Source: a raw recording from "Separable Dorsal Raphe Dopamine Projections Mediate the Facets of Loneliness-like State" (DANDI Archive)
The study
The authors ask how dopamine input from the dorsal raphe, and social isolation, affect the way central amygdala neurons represent social and non-social stimuli. Freely moving DAT-Cre mice, with ChrimsonR or control tdTomato in dorsal raphe dopamine neurons, explore a three-chamber arena for 5 min, then for 10 min with an unfamiliar juvenile mouse under one cup and a new object under another.

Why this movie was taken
It is one of many sessions, recorded group-housed with or without red light, or after 24 h of isolation. Here male C386 (P143, subordinate rank, ChrimsonR) is group-housed with red light off. Central amygdala neurons express GCaMP7f (brighter when active), imaged by one-photon miniature microscope through a GRIN lens. Left: spatially filtered fluorescence. Right: change from each pixel's 25th percentile in this clip. An outer ring is the lens rim and can flicker with motion; dark halos round active cells come from filtering. The 59.7 s clip (200 frames, about 0.3 s apart, each averaging 6 raw frames) starts 7.7 min into a 16 min recording, by protocol with juvenile and object present. Approach times and scale are not given. The authors had already motion-corrected it. The clip was not chosen for its content.

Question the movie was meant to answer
Which central amygdala neurons change activity, when and where in the field, during this unstimulated group-housed session?

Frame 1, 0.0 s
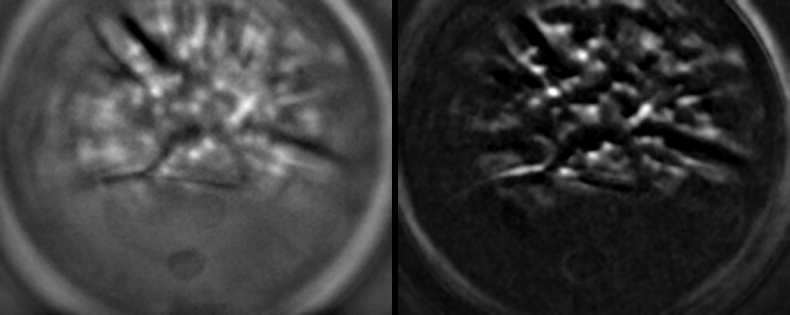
The central amygdala is a mostly GABAergic nucleus whose neurons inhibit one another and project out to brainstem, hypothalamic and extended-amygdala targets, so which cells fire together helps shape responses to threat, reward and, probably, social partners. Dorsal raphe dopamine axons end here, and in other work they act through D1- and D2-type receptors, with co-released glutamate in some cells. In this group-housed male the ChrimsonR in those neurons is not being driven, so any activity reflects endogenous input while a juvenile and an object are available. When a neuron fires, calcium enters and GCaMP7f brightens within a fraction of a second, then fades more slowly, so single spikes are not resolved here.

GCaMP-bearing tissue fills the upper and middle field, crossed by blood vessels whose haemoglobin absorbs light; the lower field shows almost no cellular signal, perhaps because labelled cells there are absent or out of focus. Several compact, soma-sized spots stand above their baseline, near the oblique upper vessel and above the central one, and may be active neurons. However, vessels also carry paired bright and dark edges, as a small tissue displacement would produce, so this frame alone cannot establish widespread firing.

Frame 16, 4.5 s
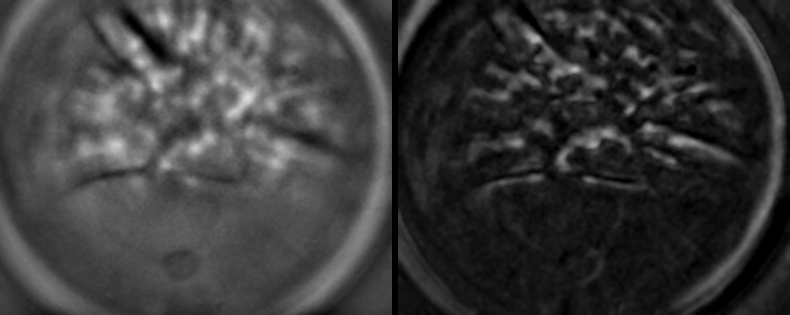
Tissue movement, rather than a shared burst of firing, dominates this interval, but a few amygdala cells change beneath it. The compact spots beside the oblique vessel and around the central one dim together until 3.0 s, regain nearly their original pattern by 3.6 s, and are largely replaced by 4.5 s with brightening along the vessels and the central arch. The vessel edges, which cannot report neuronal calcium, change with the spots, and the tissue slides along one axis by more than half a soma width within 1 s. The brain of a freely moving mouse shifts against the implanted lens, probably here during head movements or steps.

Once each site is followed with the tissue, the cell at the lower end of the oblique vessel loses about a quarter of its local contrast between 1 and 4.5 s, while a patch near the left margin, above the lower vessel, roughly doubles. Both differences persist when the tissue is compared in similar positions, so separate falls and rises in calcium are plausible. Nothing ties them to the juvenile, the object or endogenous dopamine.

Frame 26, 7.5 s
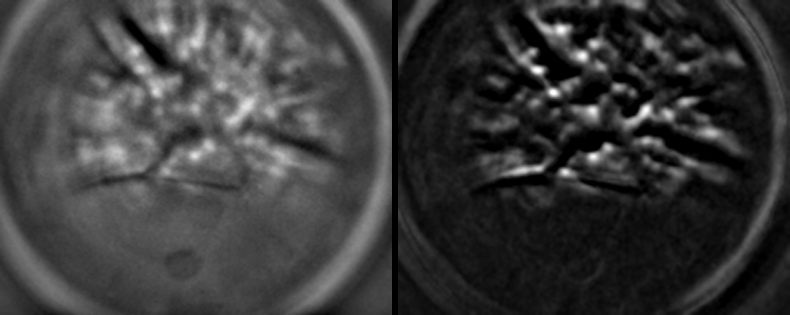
The amygdala tissue jumps between positions under the lens, and this accounts for most of the change. The pattern barely changes until 5.4 s. By 6.0 s the brightening around the central arch is gone and compact spots reappear beside the oblique vessel and above the central one, much as at the start. They hold nearly steady through 6.9 s, then strengthen together at 7.5 s as the tissue slides further and the vessels turn darker against their baseline. Dilation could also darken vessels by adding haemoglobin, but vascular responses usually build over seconds, too slowly for these steps.

The shared onset of most spots therefore says little about firing. One exception is a cell on the left flank of the oblique vessel: it is distinctly brighter from 6.0 to 7.5 s than when the tissue last sat in this position, at about 3.3 s, while its neighbours are similar. A modest calcium rise in that neuron would explain this, although its onset is hidden by the jump at 5.4–6.0 s.

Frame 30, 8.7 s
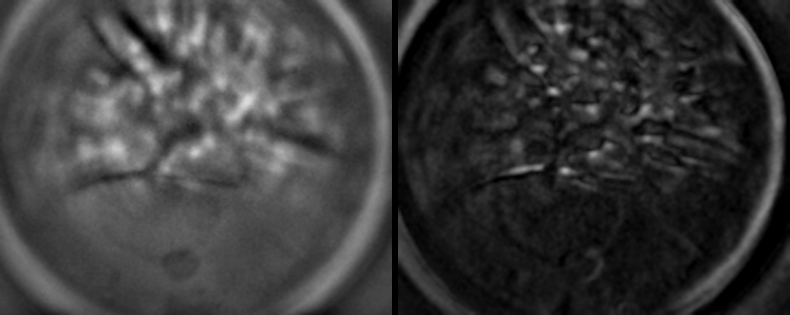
The amygdala tissue is still moving under the lens, and over these 1.2 s no neuron gives a convincing calcium response of its own. The strengthening at 7.5 s lasts only one frame: by 7.8 s the soma-sized spots are fainter and the vessels less dark, together. At 8.1 s the spots beside the oblique vessel give way to the earlier pattern of brightening around the central arch. They return to nearly the same places and relative strengths at 8.4 s, then weaken at 8.7 s.

GCaMP7f can fall substantially within a few tenths of a second, so speed alone does not exclude firing. But many cells losing and regaining the same pattern in 0.6 s, in step with vessel edges, fits a brief displacement and return better. The recurring spots are therefore probably stable GCaMP-bearing somata, whose activity has to be read by comparing moments when the tissue sits in the same place.

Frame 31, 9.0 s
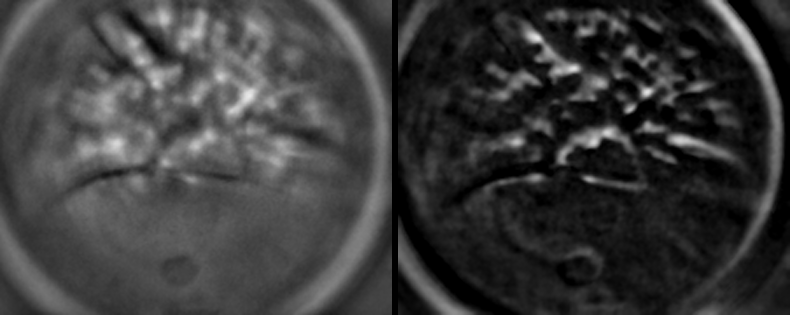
The tissue has shifted again beneath the lens, and this step is larger than most so far, so the brightening is better explained by displacement than by a burst of amygdala firing. Within one frame, the compact spots beside the oblique vessel give way to a connected mesh, and continuous bands light up along that vessel, the central arch and the vessel to its right. Along the lower vessel the bright edge switches from the upper to the lower side, as expected if the vessel moved upward. The lens rim shifts the opposite way, and a round mark in the lower field moves with the rim, so that mark belongs to the optics rather than the tissue. Relative to the lens, the brain has moved by about one soma width in 0.3 s.

The dark patches among the bright mesh should not be read as neurons silenced by local GABAergic inhibition, because displacement and filtering can produce them. Firing could still be hidden in this single step, but no soma can be assigned a calcium rise.

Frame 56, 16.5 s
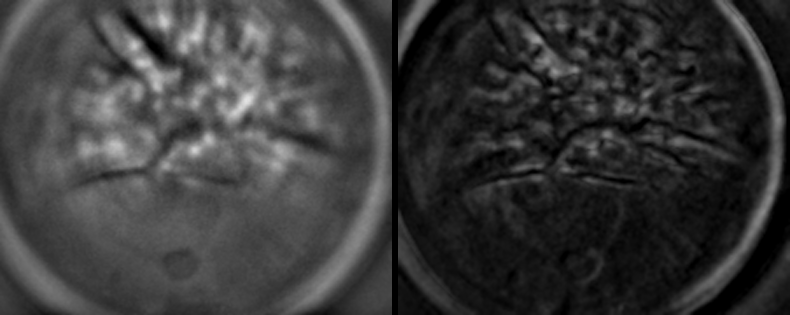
The amygdala tissue is held almost perfectly in place in the corrected movie from 9.0 to 15.6 s, which gives the first clean window for reading calcium. The bands along the vessels barely change, and after a single burst of firing GCaMP7f would have faded over this time. The lens rim keeps drifting by nearly a soma width, so the brain was still moving against the lens, and the stillness does not show that the animal held one posture. By 16.5 s the bands have collapsed together as the tissue moves back down.

The window exposes a candidate for independent activity. Just right of centre, left of the lower end of the bright patch by the arch's right shoulder, a soma-sized site is faint at 9.0–10.8 s, brightest at 12.0–12.9 s and weaker again from 14.1 s, while nearby vessel edges stay put and the rim's drift does not follow the same course. A calcium rise of about 2 s in one neuron, probably from several spikes, is the likelier reading. The cell at the lower end of the oblique vessel meanwhile keeps dimming slowly. No link to the juvenile or object can be made.

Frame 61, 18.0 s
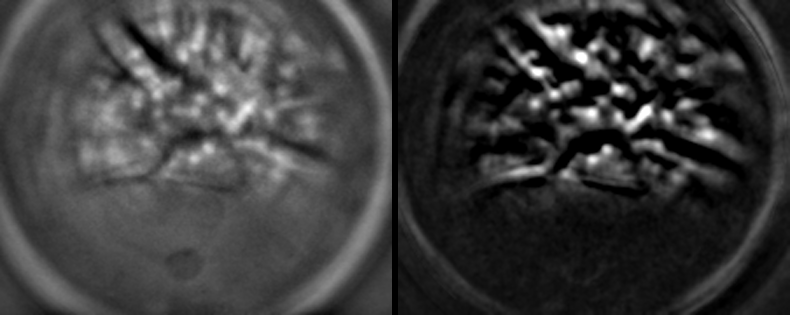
The amygdala tissue slides down beneath the lens in two steps, and the familiar soma-sized spots return with it, so this still reads mainly as movement rather than a volley of firing. At 16.8 s the spots beside the oblique vessel and on both sides of the central arch reappear. They weaken slightly through 17.4 s, then strengthen together at 17.7 and 18.0 s while the arch becomes a broad dark band. By 18.0 s the tissue lies about one soma width below its raised position, the lowest point so far. Vessels moved over formerly bright tissue look dark against baseline, so displacement explains the bands, with some change of focus or tilt as the lower vessel fades and the left-margin patches blur.

One site does more than its neighbours. Just left of the lower end of the patch at the arch's right shoulder, the cell that brightened around 12–13 s is bright again from 16.2 s, stays so at 17.1–17.4 s while the other spots ease, and peaks at 18.0 s. A second calcium rise in that neuron is plausible, although the final increase coincides with the downward step.

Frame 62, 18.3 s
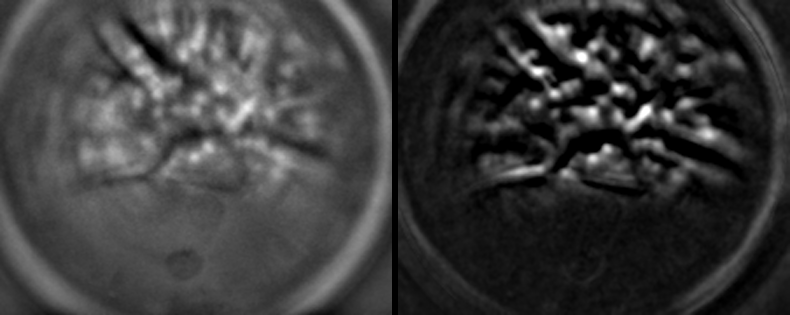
The amygdala tissue nearly holds the position it reached at 18.0 s, and no neuron clearly starts or stops firing. The soma-sized spots beside the oblique vessel and on both sides of the central arch keep their places and relative strengths. Several fade slightly together, including the pair just below the arch, while the arch stays broad and dark.

A shared, shallow fade could be GCaMP7f beginning to decay after coincident firing, but one 0.3 s step cannot separate that from a slight easing of focus, and it is no larger than earlier frame-to-frame fluctuations. The bright, elongated patch at the arch's right shoulder remains strong. It looks too long for a single round soma, so it may be neighbouring cells or neuropil squeezed between vessels, and its persistence does not by itself show sustained activity.

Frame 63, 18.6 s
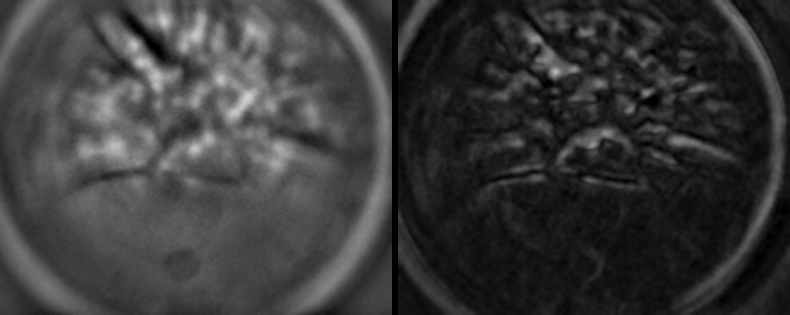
The amygdala tissue jumps out of the position it held at 18.0–18.3 s, so the abrupt loss of bright spots is not a population of neurons falling silent. Within one frame, most spots beside the oblique vessel and around the central arch lose their rise above baseline, while the broad dark arch is replaced by modest brightening. The two cells just below the arch appear to survive as a similarly spaced pair, displaced upward into the space the vessel had occupied.

The elongated patch at the arch's right shoulder likewise remains bright in the filtered fluorescence, slightly higher, but leaves a dark gap where it had been. Meanwhile the lower vessel and left-margin cells sharpen as the arch becomes fainter, so focus or tilt probably changed too. This makes decay after coincident firing a less likely reading of the slight fade at 18.3 s; no neuron's activity can be separated from this movement.

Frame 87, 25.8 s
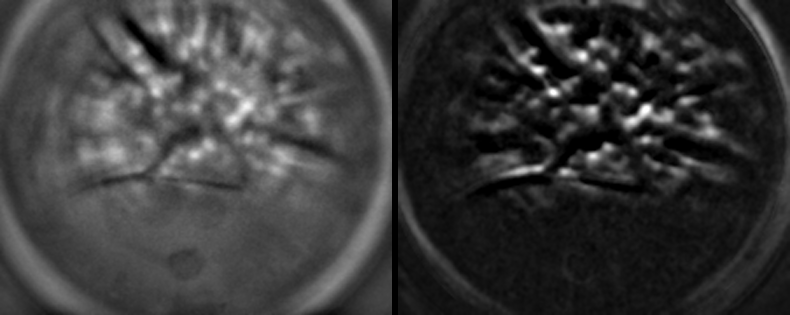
Several amygdala cells brighten on their own schedules while the tissue settles into one displaced position and then another. Just above the patch at the arch's right shoulder, a soma-sized site rises from baseline at 18.9 s to a peak at 20.4 s, during a hold in which the vessel bands are steady, and then decays over about 5 s. The cell at the lower end of the oblique vessel roughly doubles in local contrast between 18.9 and 22 s and stays high, and one to the right of the patch also brightens. Within the patch, the lower end strengthens steadily and the upper end joins from about 22 s. Overlapping but separate firing episodes in individual neurons explain this better than focus, since cells a soma width or two apart rise at different times.

Movement still produces the larger exchange of patterns: bands along the oblique vessel and arch give way to soma-sized spots between 21.0 and 22.2 s. At 25.8 s many spots brighten as the arch and lower vessel darken with a downward slide. The site above the patch nearly doubles again between 25.2 and 25.8 s, more than its neighbours, so renewed firing there is plausible.

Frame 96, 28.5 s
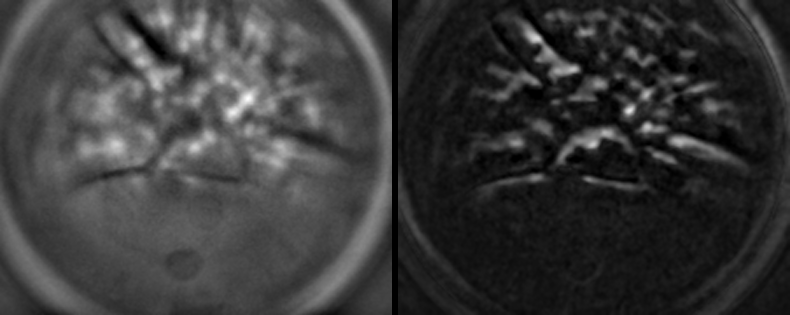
The amygdala tissue leaves its 25.8 s position and then rocks between nearby ones, so the alternating patterns are not neurons firing and falling silent in turn. By 26.4 s the soma-sized spots and dark vessels have faded together. Bands along the oblique vessel and arch strengthen at 26.7, 27.6 and 28.5 s and weaken at 27.0 and 28.2 s. The lower vessel's bright edge flips from above it at 25.8 s to below it at 28.5 s, as an upward shift would produce. Stepping, sniffing or grooming could probably rock the brain this way, but the behaviour is not shown and the sampling is too coarse to give a rhythm.

Beneath the rocking, the cells keep separate courses. Both ends of the right-shoulder patch hold the raised signal they built up over the previous several seconds, and at 26.4, 27.0 and 28.2 s, when vessel edges nearly cancel, the patch still exceeds its baseline. The site just above it declines after 26 s, and the cell at the lower end of the oblique vessel dims too. Sustained calcium in the patch while neighbours decay is more likely than an offset acting on all of them.

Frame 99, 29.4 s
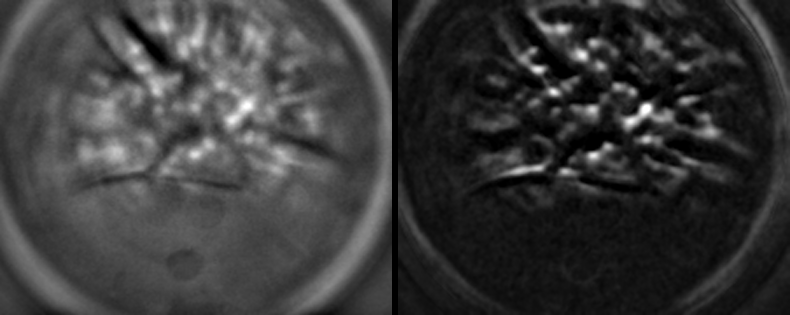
The amygdala tissue moves back down beneath the lens, so the change from bands to spots is not a fresh volley of firing, but one cell starts to brighten during it. Most of the shift occurs by 28.8 s, when the pair of cells below the arch steps downward and the vessel bands nearly cancel. By 29.1 s the familiar spots have returned beside the oblique vessel and around the arch. They strengthen slightly at 29.4 s as the arch and lower vessel darken and the lower vessel's bright edge switches back above it. On the far side of the oblique vessel, a soma-sized site gains more than half its local contrast from 28.5 to 29.1 s, well beyond its value when the tissue sat here at 22–24 s. A calcium rise beginning in that neuron is likely.

The cells at the arch's right shoulder also keep raised calcium. At 28.8 s, near the midpoint of the shift, the whole branched patch stands above baseline while most other spots are weak and many vessels show only thin edges. Compared with 22–24 s in a similar position, both of its ends are brighter, so a small offset does not explain it.

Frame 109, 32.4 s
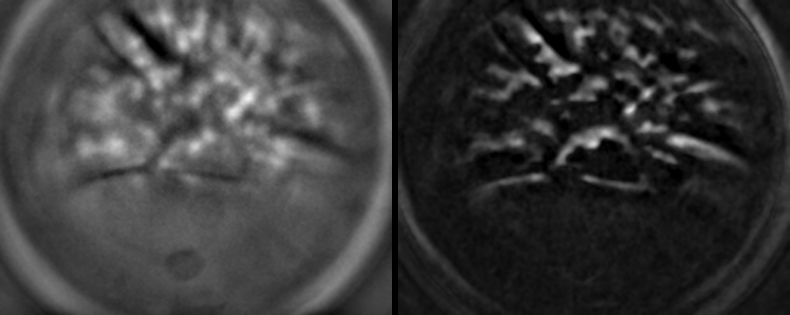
A single neuron across the oblique vessel brightens while the amygdala tissue stays low. Its soma-sized spot goes from about 43 to 70 units of local contrast between 29.4 and 30.9 s and holds to 31.8 s, as most other spots ease together until 30.9 s with the arch losing its darkness. A cell rising while its neighbours fade is what independent firing reported by GCaMP7f should look like, and small changes in position cannot move the two in opposite directions so selectively. From about 31.5 s a faint site above the right-shoulder patch also begins to climb, while the one between it and the patch continues to fade.

The right-shoulder patch stays bright through the hold, consistent with sustained calcium at both its ends. At 32.4 s the tissue steps back up: the pair below the arch and the patch lie higher, the lower vessel's bright edge switches to its underside, and soma-sized spots give way to bands. This swap, including the patch's loss of contrast, comes with the displacement and is not evidence that one set of neurons fell silent as another fired.

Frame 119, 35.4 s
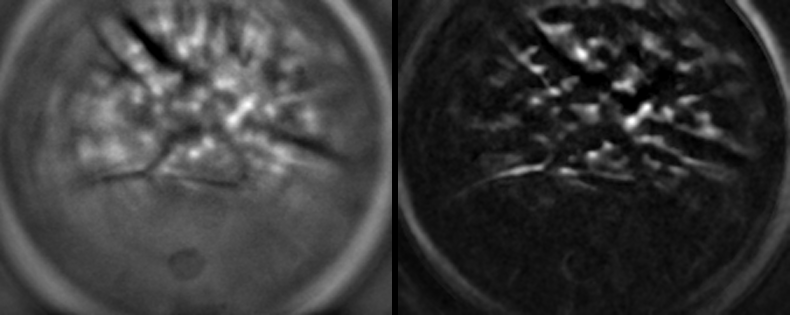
A neuron above the right-shoulder patch switches into strong activity. Its soma-sized site, barely above background at 31.5 s, climbs through 33.6 s and reaches a high level by 35.1–35.4 s. The rise spans a movement, since the bands along the arch and oblique vessel collapse by 33.0 s and are nearly gone by 33.3 s. It remains when 34.2–35.4 s is compared with 29.7–31.5 s at the same tissue position, where it is by far the largest change in the field. GCaMP7f building up over about 3 s points to a train of spikes rather than one.

Other cells differ in timing and size. A spot left of the lower end of the oblique vessel brightens more gently, the lower end of the right-shoulder patch strengthens a little further, and the site between the patch and the newly active cell keeps fading. Most spots beside the vessels also strengthen from 33.9 s as the tissue slides slightly down, and that shared part is movement. The opposite courses of cells about one soma width apart rule out focus drift as the whole explanation; local inhibition between them is possible but untested.

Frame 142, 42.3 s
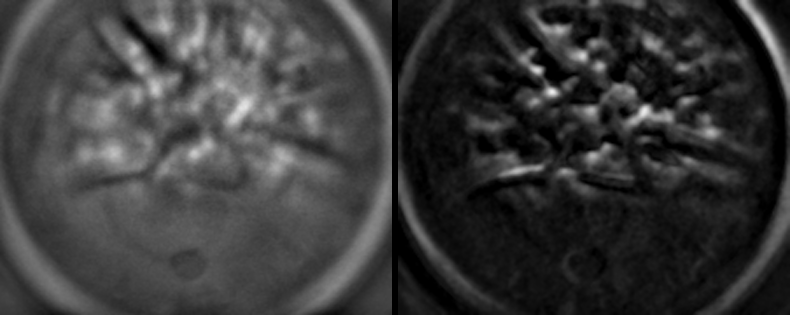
Activity passes from one amygdala cell to another as the tissue shifts and returns. The neuron above the right-shoulder patch peaks near 35.7 s and loses about half its signal by 42.0 s, and the lower end of the patch declines with it. Meanwhile the cell at the lower end of the oblique vessel rises by more than half between 36.9 and 39.3 s and stays high, its neighbour to the left levels off, and the upper cell of the pair below the arch also brightens while its partner does not. A comparison of 39–41.7 s with 35.4–36.9 s in the same position keeps these opposite changes, so separate calcium signals explain them better than focus drift. The shared swings, with spots easing by 39.0 s, thin vessel edges at 39.9 s and spots back by 41.1 s, are movement.

At 42.3 s a rounded, ring-like patch appears just above and beside the right-shoulder patch. Cells and vessels lose fine detail across the whole field in this one frame, so blur during a movement could spread light into a normally dark gap. It is a poor candidate for a neuron starting to fire.

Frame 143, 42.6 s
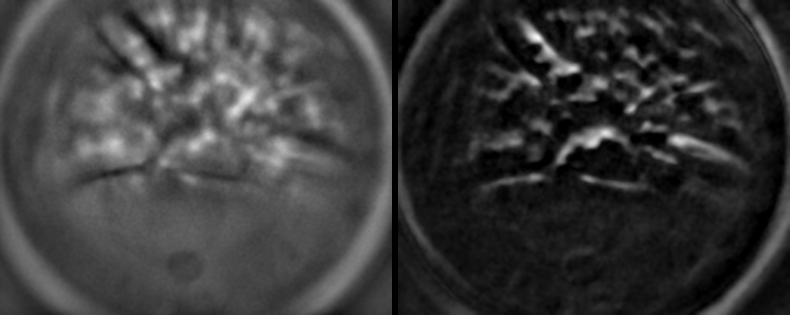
The amygdala tissue jumps upward beneath the lens, so the sudden exchange of soma-sized spots for bands does not show one group of neurons falling silent as another fires. The pair of cells below the arch shifts upward and merges into a bright band along the space the vessel had occupied. The lower vessel moves the same way, and the bright edge of its left limb switches to its underside.

The ring-like patch above the right shoulder disappears within this single step, breaking into short fragments, while vessels that were blurred at 42.3 s sharpen. GCaMP7f in an active neuron would more likely have dimmed in place over several frames, so the patch was probably movement blur or a brief change of focus. The right-shoulder patch itself remains bright in the filtered fluorescence, slightly higher, so its loss of contrast against baseline is not evidence of silencing.

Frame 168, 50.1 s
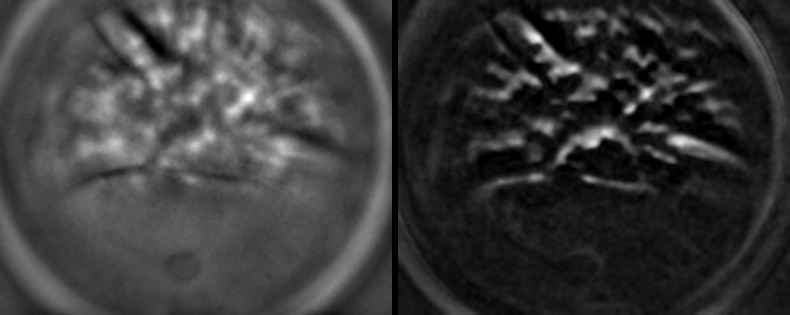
Three amygdala sites show calcium changes of their own while the tissue is held almost motionless in its raised position. On the lower vessel's upper edge a compact spot flashes up between 42.9 and 43.8 s and has halved by 44.4 s, a brief transient of about 1 s. Just outside the arch's left limb, a faint site climbs steadily from 44.1 s and is highest near 48.6 s. Within the right-shoulder patch, the spot at its upper end strengthens from 44.4 s and is still rising at 49.8 s, gaining well over half its earlier local contrast. The long band along the right-hand vessel and most nearby spots change little, so repeated firing in these cells is the likeliest cause.

The lens rim and the round mark that moves with it brighten strongly at 44.4–46.2 s because they shift against the tissue by more than a soma width while the tissue stays put in the frame; the patch keeps rising after they return. At 48.3–48.9 s the tissue partly moves back and most bands weaken, yet the whole patch stays above baseline. The spot is dimmer for one frame at 50.1 s.

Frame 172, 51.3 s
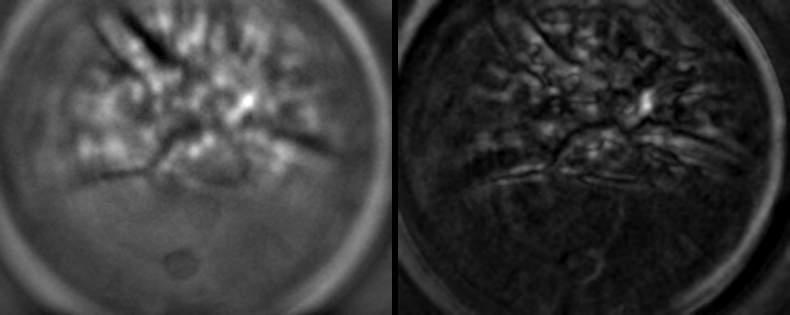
The cell or cells at the upper end of the right-shoulder patch continue the slow calcium rise begun at about 44 s. While the amygdala tissue holds its raised position, that compact spot regains its strength from 50.1 to 50.7 s and stays bright at 51.0 s, as the vessel bands change little. The dip at 50.1 s lasted a single frame and does not mark a decay. By 51.3 s the tissue has moved back down and the bands collapse, yet the spot still stands clearly above baseline among faint, mostly cancelling edges, and it is also the brightest point in the filtered fluorescence. Continuing firing in one neuron, or a few neighbours, would explain this.

The lens rim flares at 50.4 s because it shifts against tissue that stays in place, so it says nothing about the cell. At 51.3 s the spot is stretched along the direction of movement, as expected if the tissue slid during the frame. The site outside the arch's left limb also keeps most of its raised signal. Nothing ties either to the juvenile or object.

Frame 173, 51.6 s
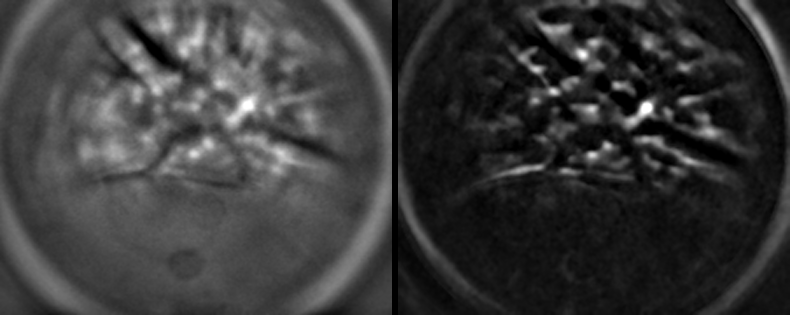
The amygdala tissue continues into its lowered, spot-rich position, so the sudden brightening of many cells is better explained by displacement than by a coordinated volley of firing. Within one frame the spots beside the oblique vessel and around the arch strengthen together, while that vessel and the right-hand one become broad dark bands. The lower vessel sharpens into a thin line, and the round mark that moves with the lens rim nearly disappears.

The return allows a fair comparison with 41.7–42.0 s, when the tissue last sat here. The cell or cells at the upper end of the right-shoulder patch are now brighter by more than half, confirming that their calcium rose during the raised hold, whereas the cell at the lower end of the oblique vessel and the one above the patch are dimmer than before. The spot is compact rather than stretched, so its elongation at 51.3 s was motion blur. It is only slightly brighter than at 51.3 s in the filtered fluorescence, so its jump in contrast does not show a new burst.

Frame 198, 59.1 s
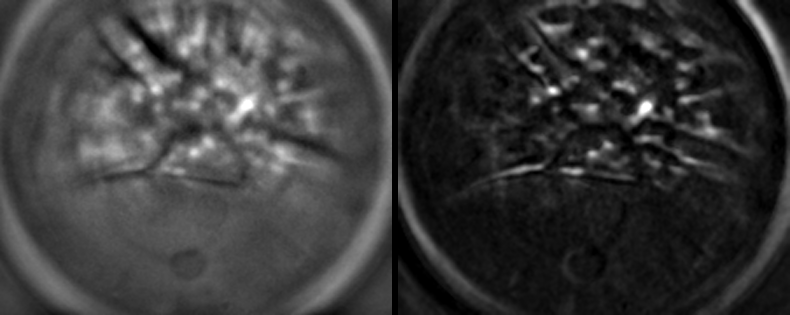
The neuron on the lower vessel's upper edge fires the clearest calcium transient of the clip. Its compact spot leaves baseline near 52.8 s, peaks at 54.6 s and falls smoothly to about half by 59 s, while the vessel beside it stays put. GCaMP7f signals can halve in about 0.3 s (PMC10060165, in fly visual neurons), so a 2 s rise and a decline of several seconds suggest a burst of spikes followed by dwindling firing or slow calcium clearance. Over the same seconds the cell at the lower end of the oblique vessel also rises, from 53 to 55 s, but then stays high, and a cell to the right of the right-shoulder patch brightens more gradually.

The cell or cells at the upper end of that patch reach their highest level near 54 s and decline only slightly by 59.1 s; the core reaches the top of the display range, so the true peak may be higher. Compared with earlier visits to this tissue position, the plateau is a real increase and not a constantly bright cell. The tissue rides up at 52.8 s, bringing back bands along the arch, then returns by 54.0 s and stays nearly still.

